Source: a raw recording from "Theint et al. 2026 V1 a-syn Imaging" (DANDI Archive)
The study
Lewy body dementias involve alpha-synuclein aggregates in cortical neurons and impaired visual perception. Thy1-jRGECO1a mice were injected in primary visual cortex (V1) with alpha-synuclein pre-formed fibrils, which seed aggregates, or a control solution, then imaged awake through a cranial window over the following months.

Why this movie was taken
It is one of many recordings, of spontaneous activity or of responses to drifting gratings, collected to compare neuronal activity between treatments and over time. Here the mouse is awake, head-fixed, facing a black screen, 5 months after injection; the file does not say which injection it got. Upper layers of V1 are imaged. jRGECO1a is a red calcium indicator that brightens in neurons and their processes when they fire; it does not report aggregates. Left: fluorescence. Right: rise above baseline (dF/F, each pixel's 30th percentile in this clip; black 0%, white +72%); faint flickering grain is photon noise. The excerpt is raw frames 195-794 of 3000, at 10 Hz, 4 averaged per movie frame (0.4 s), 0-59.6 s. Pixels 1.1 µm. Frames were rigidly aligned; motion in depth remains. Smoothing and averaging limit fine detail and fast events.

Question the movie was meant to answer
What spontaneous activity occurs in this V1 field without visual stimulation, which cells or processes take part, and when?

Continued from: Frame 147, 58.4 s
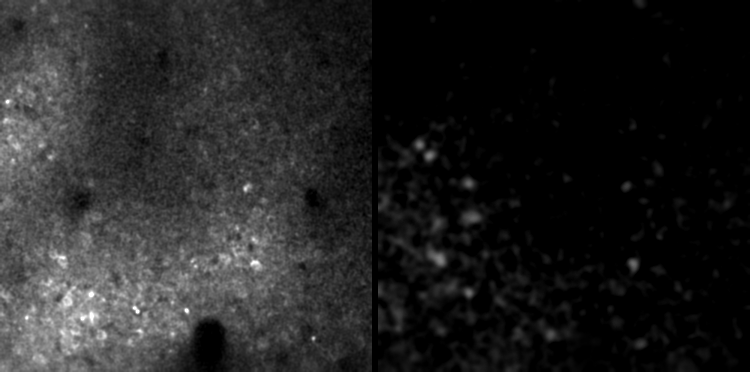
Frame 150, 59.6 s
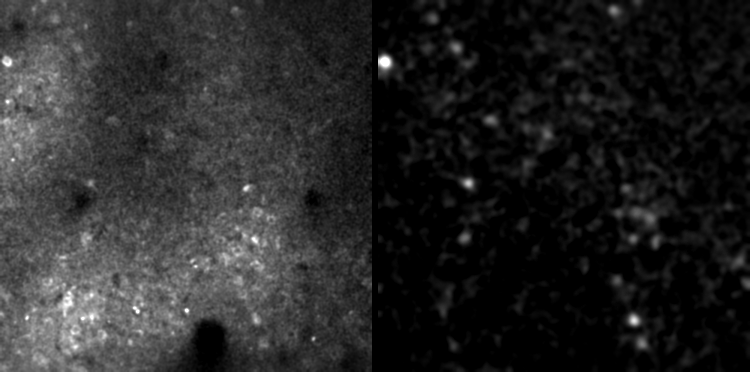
The clip ends with sparse, staggered firing, led by one neuron that was not active a second earlier. A cell at the left margin, in the upper left patch, goes from barely raised at 58.8 s to the top of the dF/F scale at 59.2 s and stays there at 59.6 s. Its bright ring in raw fluorescence, with the nucleus dark, makes sustained spiking far likelier than refocusing, and the fast indicator would have let it dim between frames had it stopped.

Others take turns. Below and to the right of the left-hand void, a cell peaks at 58.8 s and is gone by 59.6 s, while a second, directly below the void, rises at 59.2 s and then dims. The cell beside the void strengthens through 59.6 s. Above and right of the large vessel, an elongated site fades as a cell nearer the vessel brightens. They lie more than 40 µm apart, so this is a handover between cells.

The neuropil returns to about its usual level, faintly higher in the upper field and lower in the lower left. Cell outlines change little over this second, so the lower-left signal at 58.4 s probably faded because local drive waned.

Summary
Upper-layer V1 pyramidal neurons spike on thalamic, recurrent and arousal-related input; calcium entry brightens jRGECO1a. In V1 of Thy1-jRGECO1a lines the signal halves in about 0.11-0.18 s [PMC6181368], so transients lasting more than a frame mean continued spiking. In this clip, firing was sparse and mostly asynchronous: about 120 sites were active at some time, but usually about three at once. The cell above the lower cell-rich patch and a left-patch cell burst together at 8.4 s and again around 13.6 s. About six cells in and below the central patch rose together at 22.4 s. One of them burst again at 27.2 and 30.4 s, and a left-patch cell fired repeatedly from 38 to 55 s. Recruitment was broadest from 34.4 to 35.2 s, with 12 to 16 sites active, more than expected if the cells fired independently. Neuropil lifts of up to 15% alternated with lulls (18.0, 32.4, 38.8, 45.6 s). Bright bodies that do not follow calcium did not track these swings, so they are mostly real activity. The broad lifts at 3.2, 16.4, 34.4 and 57.6 s came with, or just before, tissue displacement, so the mouse probably moved.

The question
The movie answers this largely. Without visual stimulation, V1 showed brief, spatially scattered transients, mainly in compact sites sized like cell bodies, with occasional co-activation and no event in which most neurons joined. At its peak about 13% of the active sites were up together. Nearby neurons, under about 30 µm apart, were more alike in their activity than distant ones. The best evidence is single cells bright in fluorescence and dF/F while their surroundings stayed low: 13.6, 27.2, 30.4, 38.0, 45.2, 47.6 and 59.2-59.6 s. The neuropil took part too, but lifts that accompany displacement may be partly focus. Focus matters less for cell bodies about 10 µm wide, which change little with a few microns of depth [PMC7318612]. Spike counts and exact order are unresolved at 0.4 s, and cells firing steadily would be hidden by the baseline. Behaviour was not recorded here. In other work, fibril seeding raised spontaneous activity and synchrony in somatosensory cortex [PMC8643497], but this clip alone cannot show treatment effects.

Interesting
1. Some neurons fire repeatedly, and some distant ones repeat together. A central-patch cell was active about eleven times and a left-patch cell about nine. The 8.4 and 13.6 s pair, about 185 µm apart, and a second pair at 42.0 and 49.6 s overlapped more than time-shifted versions of their traces. Recurrence is sure; shared input is moderate, because the pairs were chosen after seeing them. Test: find ensembles in one half of the full recording and check them in the other, then patch the cells.

2. The strongest recruitment at 34.4-35.2 s began as the tissue started to move, and the neuropil fell before the displacement was greatest. A movement-linked arousal signal could drive it, with recurrent relay to a second set. Confidence is moderate for a real event and low for its cause. Test: image several planes quickly with pupil and running recorded, and see whether neuropil lifts follow movement onset.

3. Several small, very bright bodies, including one beside the large vessel, persist from 0.0 to 59.6 s without matching dF/F transients. Persistence is clear; identity is not. They could be indicator trapped in lysosomes, reported for jRGECO1a in virus-injected and Thy1 mice [PMC4846379, PMC6181368], lipofuscin or unhealthy cells; they should not be read as alpha-synuclein aggregates. Test: check emission spectra, then stain for LAMP1 and phosphorylated alpha-synuclein.

